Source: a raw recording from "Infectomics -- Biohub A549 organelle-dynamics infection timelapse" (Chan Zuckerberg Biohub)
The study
Live A549 human lung adenocarcinoma cells carrying fluorescent reporters are imaged in 3D over time on Mantis, a combined label-free and light-sheet microscope. With this marker, 45 fields were filmed with dengue virus at MOI 5 and 9 in an uninfected control well. The archive was made to follow organelles during infection; nobody chose this field for what it shows.

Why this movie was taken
It is one of the dengue fields. Left panel: fluorescence, green = TOMM20 (mitochondria), magenta = pAL40 (viral infection reporter). From general knowledge, not the record, flavivirus sensors of this kind are anchored in the endoplasmic reticulum and are designed to move into the nucleus once cut by the viral protease. Right panel: label-free phase of the same field, one plane. 67 frames, 30 min apart, 4 to 37 h after infection (taking the archive's 'hours post perturbation' as the first frame); 0.227 µm per pixel. Virus was added before filming began. Fluorescence is a projection that may miss part of the cells' depth, shown with gamma 0.7 and fixed contrast; the brightest parts can saturate. Bleaching, drift and focus are uncorrected.

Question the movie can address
Do the reporter's location, the mitochondria and cell shape change over these hours, and if so, when and in which cells?

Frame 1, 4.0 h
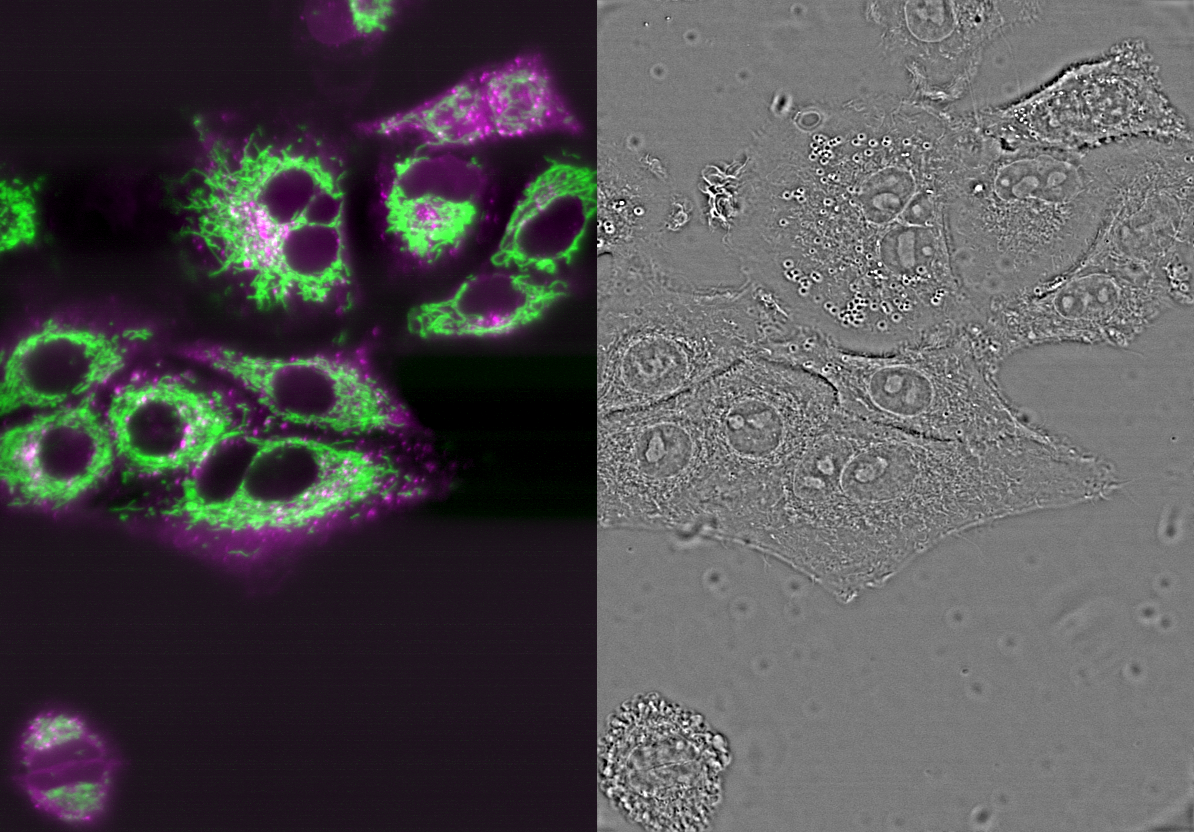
These are A549 lung epithelial cells, whose TOMM20 reporter marks the mitochondrial outer membrane, and the experiment asks how dengue reshapes them. Dengue enters by endocytosis, and its RNA is translated and copied on endoplasmic reticulum membranes. There the viral protease NS2B3 cuts the polyprotein and, if pAL40 works like similar sensors, frees a reporter fragment to enter the nucleus. Nuclear pAL40 would therefore report viral translation rather than entry.

At 4 h most cells look uncommitted. They are spread, with clear nucleoli, and their mitochondria form dense filamentous networks around the nucleus. pAL40 lies mainly in cytoplasmic puncta and juxtanuclear clusters, leaving most nuclei dim. The puncta suggest that some reporter sits in Golgi or endolysosomal compartments rather than evenly through the ER. A cell beside the large multinucleate one, and another at the upper edge, already have more nuclear signal; this could be early cleavage, but baseline leakage or overlying cytoplasm in the projection is as likely this soon. One cell at the left edge carries almost no pAL40 anywhere, under a fifth of the signal in other cells, so its sensor may be uninformative.

The cells also differ before any clear viral effect. The multinucleate cell holds many round, refractile bodies, probably lipid droplets or vacuoles. The isolated rounded body holds two smooth oval nuclei facing each other across a thin pAL40-positive line, each backed by its own cap of mitochondria, so it is probably two daughter cells still pressed together, or a binucleate cell.

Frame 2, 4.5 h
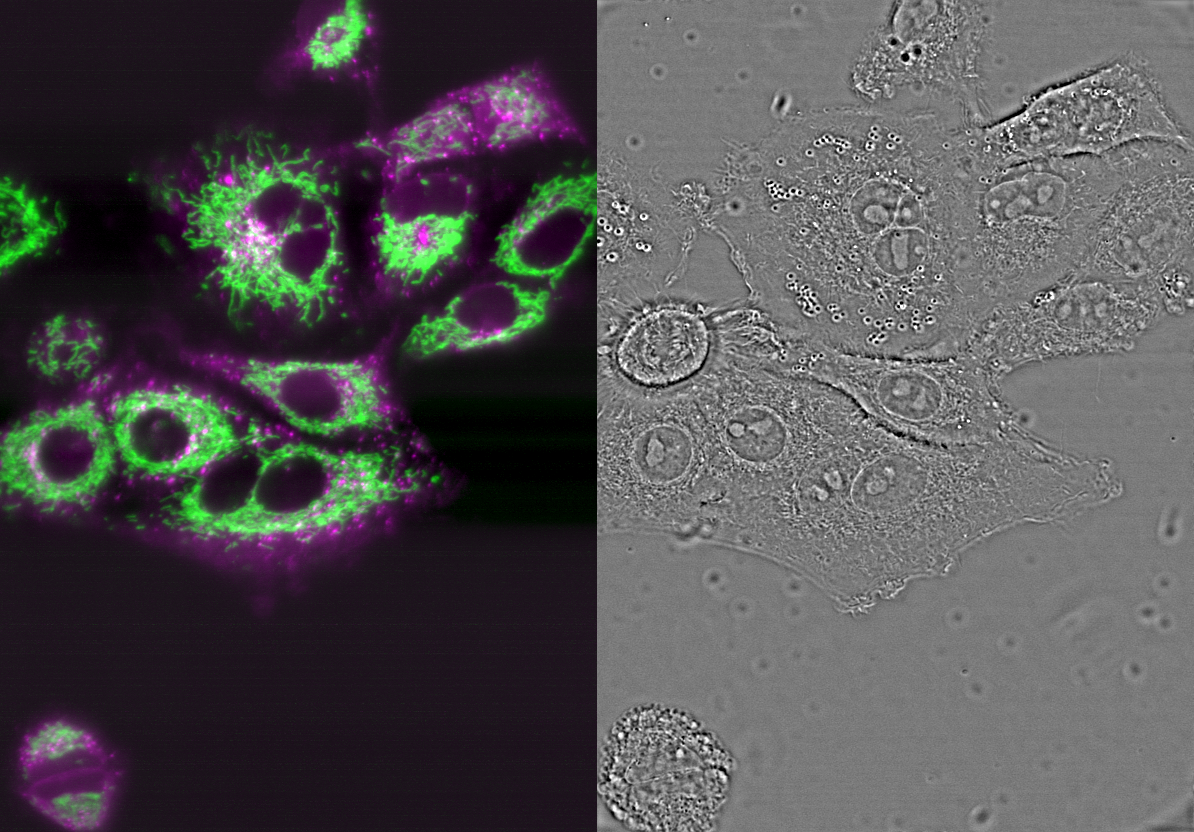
One cell in the left-hand cluster has rounded up within 30 min, almost certainly to enter mitosis. Its spread body with an interphase nucleus has become a refractile sphere, with thin strands running to its neighbours that are probably retraction fibres. The dense TOMM20 ring around its nucleus has become short, separate filaments scattered through the sphere. In dividing cells, CDK1 drives rounding and Drp1-dependent mitochondrial fission, so this probably reflects the cell cycle rather than viral damage. A dying cell would also round, but there is no blebbing here. Its lower TOMM20 signal may partly mean that the taller cell exceeds the imaged depth.

The isolated rounded pair is unchanged: two nuclei still face each other across a thin pAL40-positive boundary, between two mitochondrial caps. Two intact nuclei mean that it is not in mitosis; it is either a finished division that has not respread or a binucleate cell.

Elsewhere the mitochondria stay filamentous and pAL40 stays punctate or juxtanuclear. No nucleus clearly gains reporter, so there is still no convincing sign of viral protease activity.

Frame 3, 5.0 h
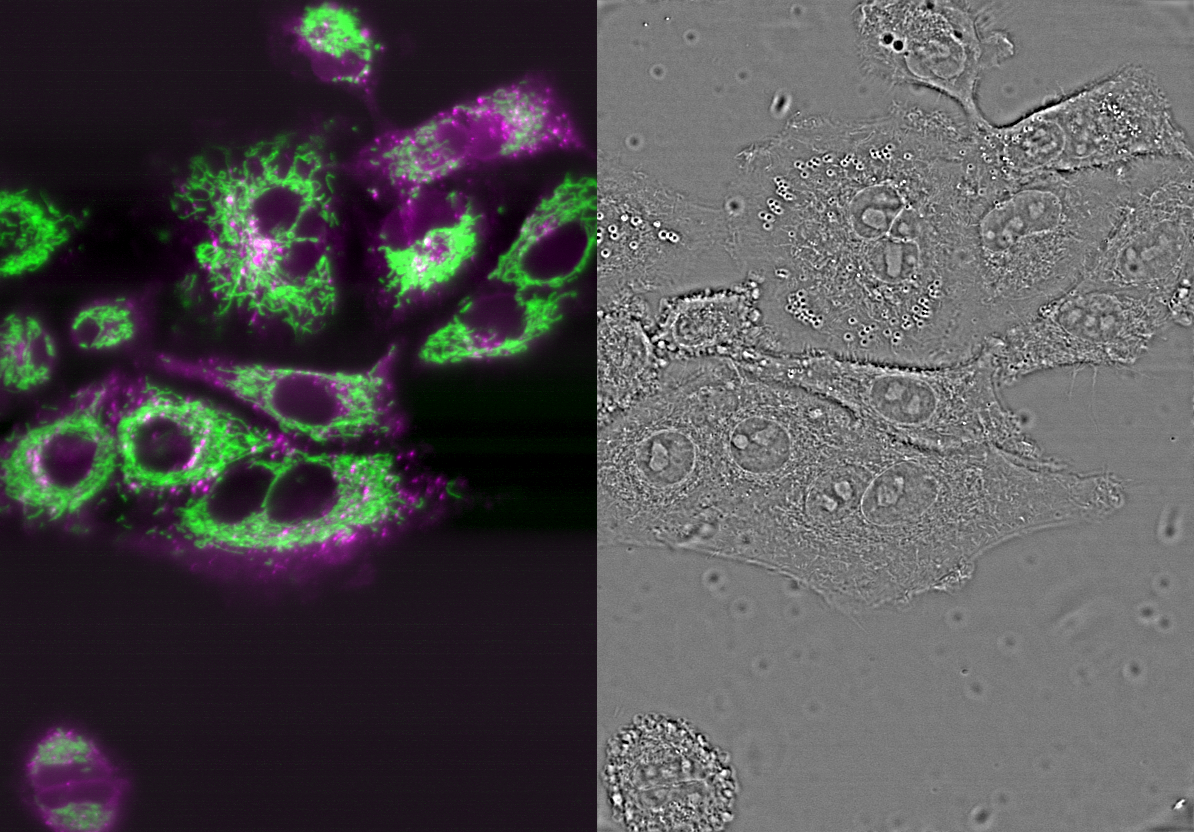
The cell that rounded up half an hour ago has divided, which confirms mitosis rather than virus-induced death. Two smaller cells now lie side by side where the single sphere was, each with its own share of mitochondria. The inner daughter is already angular and regaining attachment, and its mitochondria curve around a clear space that is probably the re-forming nucleus. Anaphase and furrowing therefore fell between frames. The mitochondria scattered through the sphere at 4.5 h were probably set up for roughly equal inheritance, and the daughters' networks are already denser.

The isolated rounded pair still shows two nuclei separated by a thin pAL40-positive line, with a mitochondrial cap behind each. This arrangement is mirror-symmetric, as expected for sister cells left pressed together after cytokinesis, although a single binucleate cell cannot yet be excluded.

Elsewhere mitochondria stay filamentous and no nucleus convincingly gains pAL40, so viral protease activity remains undetected, and at least one cell in this virus-exposed field could still divide.

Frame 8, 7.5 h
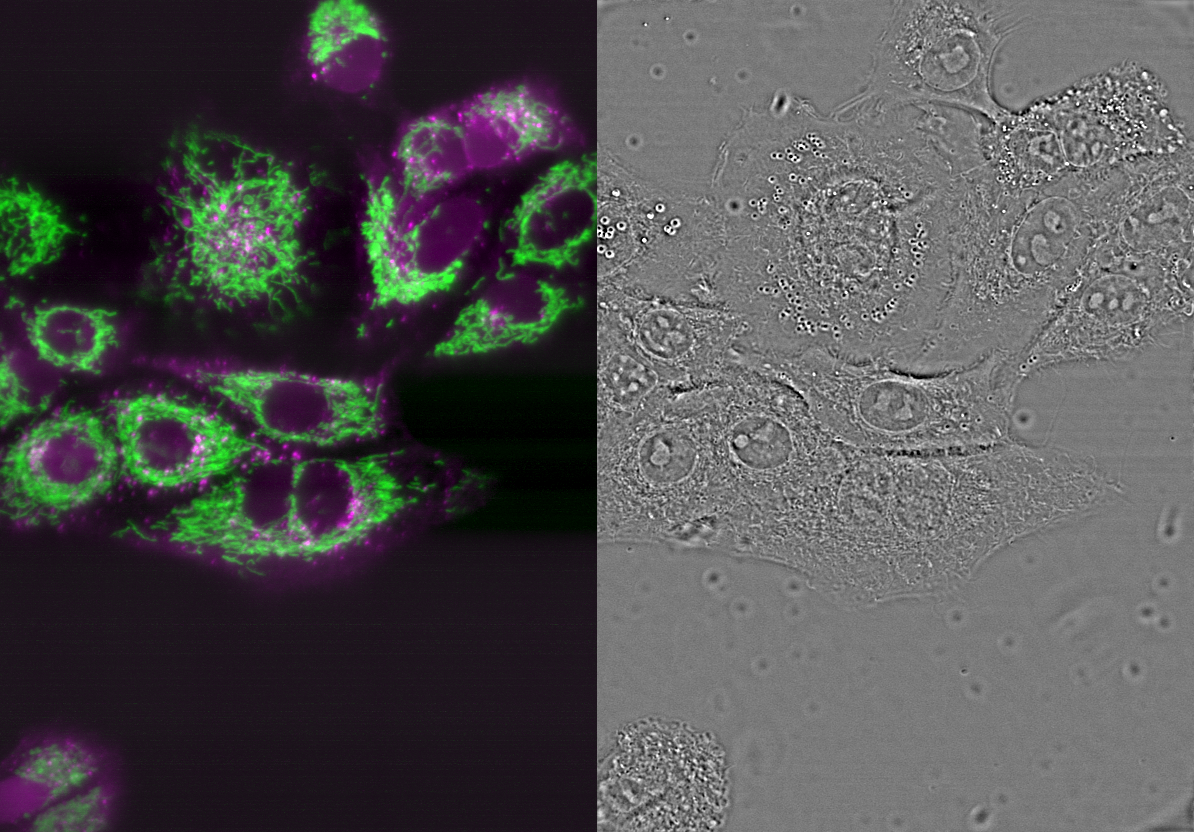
The most suggestive change is in pAL40: a few cells now carry diffuse reporter throughout the nucleus. The upper-edge cell has shown this since about 6 h, and the cell beside the multinucleate one keeps a clear nuclear fill while its mitochondria shift to curve around the nucleus. Early protease cleavage could do this, but both were already suspect at 4 h, and the upper cell's mitochondria moved aside, exposing its nucleus. A fainter rise in several lower-cluster nuclei at 7.5 h is too recent to trust.

The mitotic daughters have re-entered interphase, respreading with nucleoli and perinuclear mitochondrial rings. The isolated rounded pair is flattening, and a cleft now runs between its mitochondrial masses, favouring two daughter cells over one binucleate cell. The upper of the two also has a smooth, pAL40-filled nucleus, brighter than its cytoplasm.

In the multinucleate cell, mitochondria and pAL40 puncta progressively cover the nuclei, probably through organelle or nuclear repositioning; nuclear envelope breakdown is possible. The network remains filamentous. Dengue protease can cleave mitofusins and impair mitochondrial fusion in A549 cells [PMC4696832], but nothing here shows fragmentation yet.

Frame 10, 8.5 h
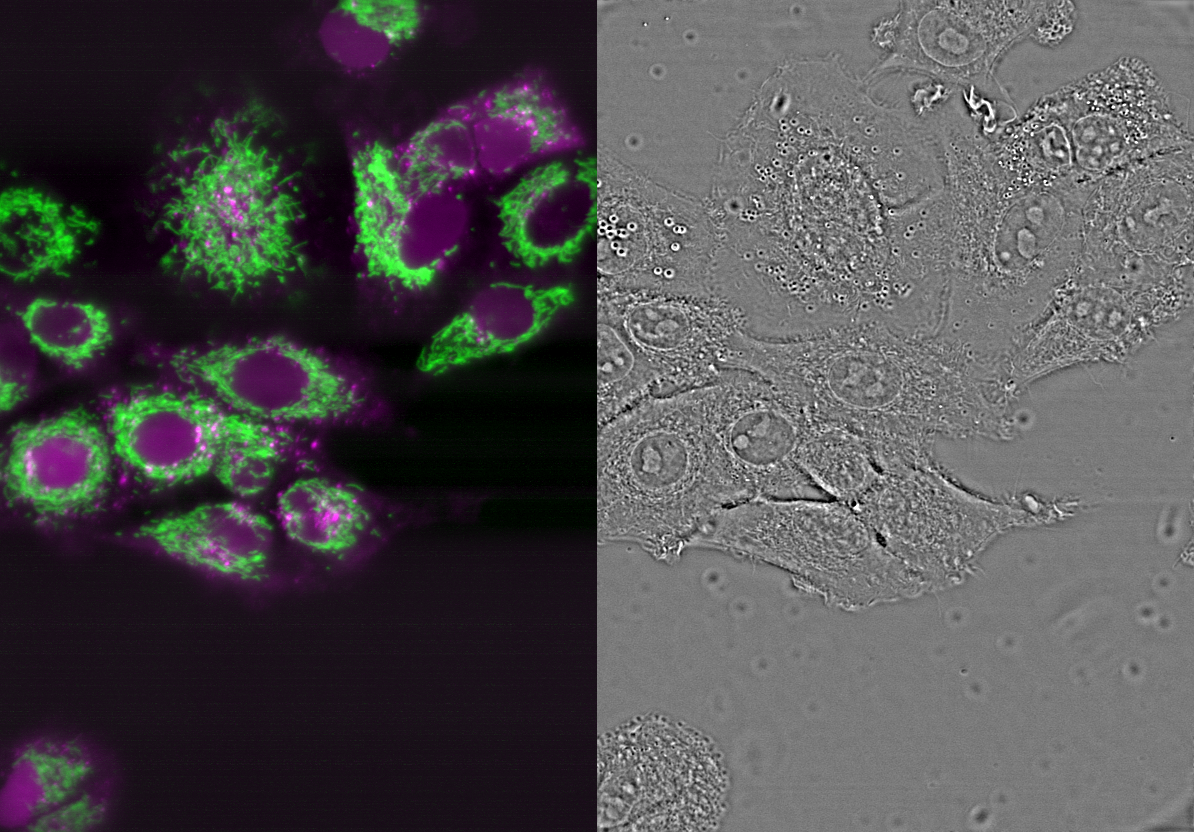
A binucleate cell at the base of the lower cluster has gone through mitosis and apparently split three ways. At 7.5 h its two nuclei shared one spread cytoplasm. By 8.0 h it was a single sphere with retraction fibres and short, scattered mitochondria. At 8.5 h three bodies meet at a cleft junction, each with its own mitochondria and pAL40 puncta. A binucleate cell can enter mitosis with extra centrosomes, so a tripolar spindle is the likely cause, probably giving aneuploid daughters. The furrows are fresh, and two daughters could still fuse again. Nothing here requires a viral cause, since the two nuclei predate the division.

The faint nuclear pAL40 I distrusted at 7.5 h has held and strengthened. Three lower-cluster neighbours now show smooth nuclear fill inside intact mitochondrial rings, as does a smaller cell to their right, while other nuclei stay dim. This cell-to-cell difference fits early protease cleavage, although a focus shift could contribute. Mitochondria in these cells remain filamentous, so any cleavage precedes visible mitochondrial damage.

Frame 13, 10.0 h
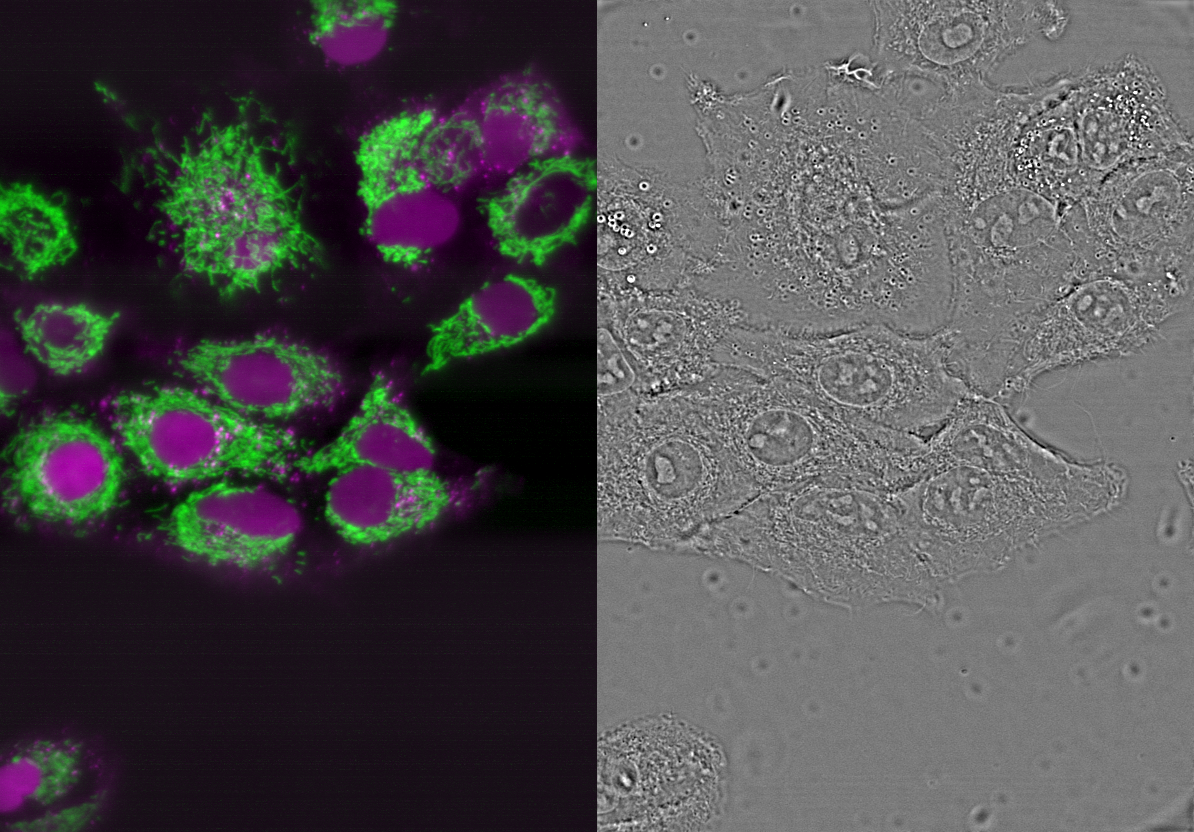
The cells are gaining nuclear pAL40, most strongly at the left of the lower cluster and in the corner cell below it. Nuclei that held about 0.4 times the perinuclear signal at 4 h now hold roughly twice that signal in the typical cell, while several nuclei in the upper half stay dim. The steady rise since 7.5 h makes a brief focus shift unlikely. Nuclei in uninfected wells of the same experiment stay at about half the perinuclear signal over the same hours, so leakage alone is unlikely too. The rise fits accumulating cleaved reporter, hence viral translation, with timing that varies between cells.

All three products of the tripolar division have rebuilt nuclei with nucleoli and are respreading. Smooth pAL40 filled two nuclei by 9.0 h and the third by 9.5 h. That speed suggests re-import of soluble reporter already present in the mother, so it need not mean new cleavage. The two right-hand nuclei now abut and the clefts have faded, so re-fusion of those daughters remains possible.

In the multinucleate cell, a nucleus with nucleoli re-emerges through the mitochondria, favouring repositioning over envelope breakdown. Mitochondria remain long and filamentous, so rising nuclear reporter still precedes visible fragmentation.

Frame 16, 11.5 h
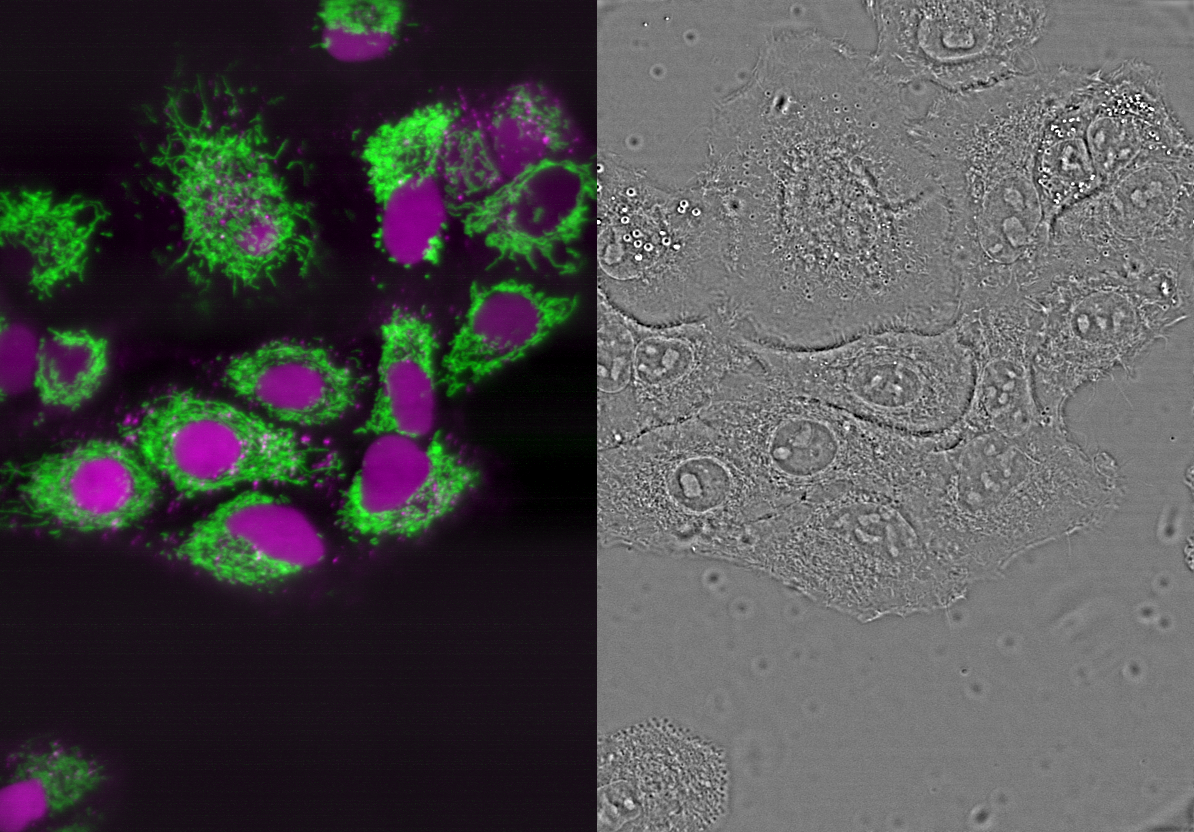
The two right-hand products of the tripolar division are behaving as separate cells, so the re-fusion I raised at 10 h now looks unlikely. The upper one narrows and pulls away, taking its nucleus and mitochondria with it, and by 11.5 h the two mitochondrial networks are distinct. Post-mitotic respreading and migration probably drive this; complete cytokinesis is not proven, since a thin bridge could persist.

In the lower cluster, the cell next to the leftmost one gains nuclear pAL40 gradually, about threefold since 7.5 h, and approaches that already bright neighbour. The tripolar daughters also brighten modestly, beyond the rapid filling seen after division. As these nuclei fill, the pAL40 around them falls to less than half its 4 h level, a larger loss than in uninfected cells, where bleaching also acts. Reporter is therefore probably leaving a cytoplasmic pool for the nucleus, as cleavage from a membrane anchor would predict. The small cell at the left and the right-edge cell keep dim nuclei, so the timing is cell-specific; variable reporter expression could contribute.

Even the cells with the brightest nuclei keep filamentous mitochondria and a spread shape. If pAL40 is reporting protease, viral translation has not yet collapsed the network or rounded the cells.

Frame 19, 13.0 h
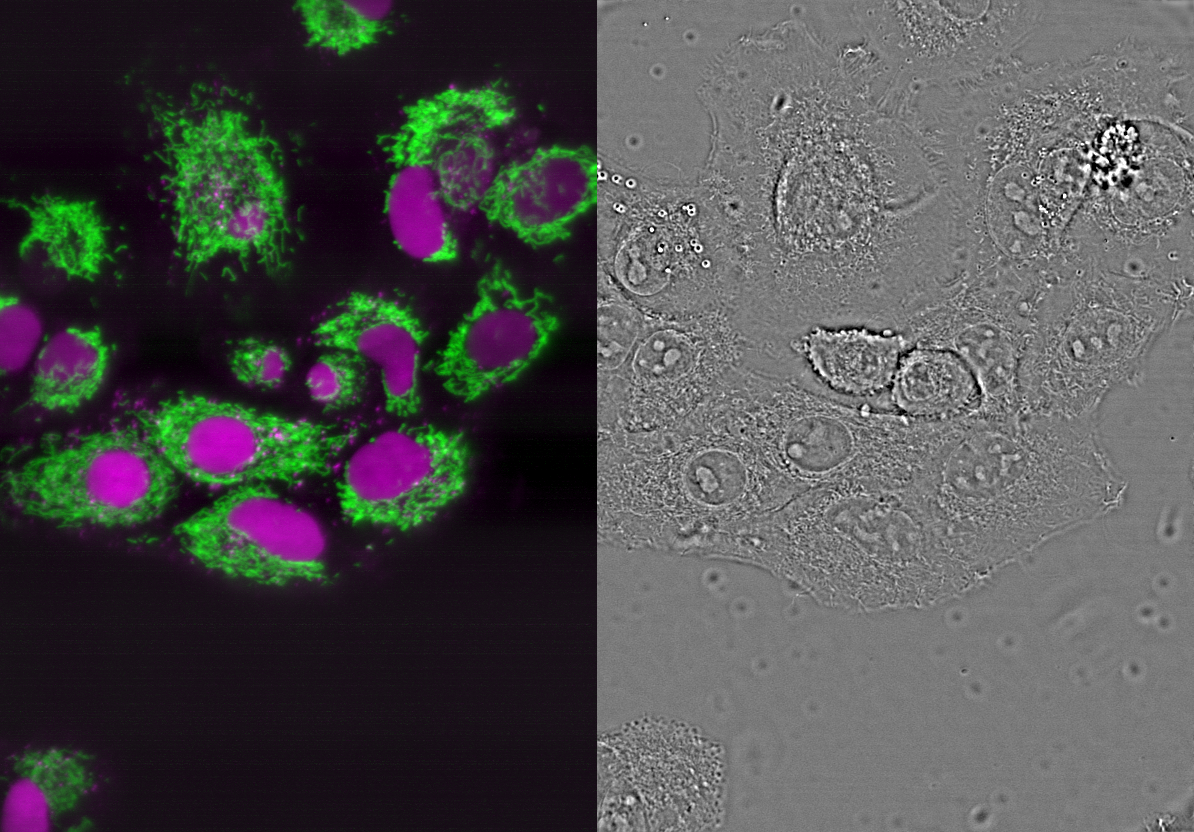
One lower-cluster cell with a clearly pAL40-filled nucleus has divided, so whatever fills its nucleus did not block mitosis. By 12.0 h it contracts and loses its nucleoli, and pAL40 leaves the nucleus, probably as the envelope breaks down. By 12.5 h two rounded daughters still touch, and by 13.0 h both have small nuclei that have regained reporter. This release and return within an hour supports re-import of soluble reporter, as I proposed for the tripolar division, so it says nothing about new cleavage.

In the upper right, the granule-laden cell dies. It contracts, then collapses by 12.5 h into a dense, lobed remnant, and its TOMM20 and pAL40 signals nearly vanish. Apoptosis is likely, but lytic death is possible. Its nuclear pAL40 was only modest, so this death does not track the reporter, and a viral cause is unproven.

The small left-hand cell, dim at 11.5 h, now gains nuclear pAL40. Surviving cells keep filamentous mitochondria.

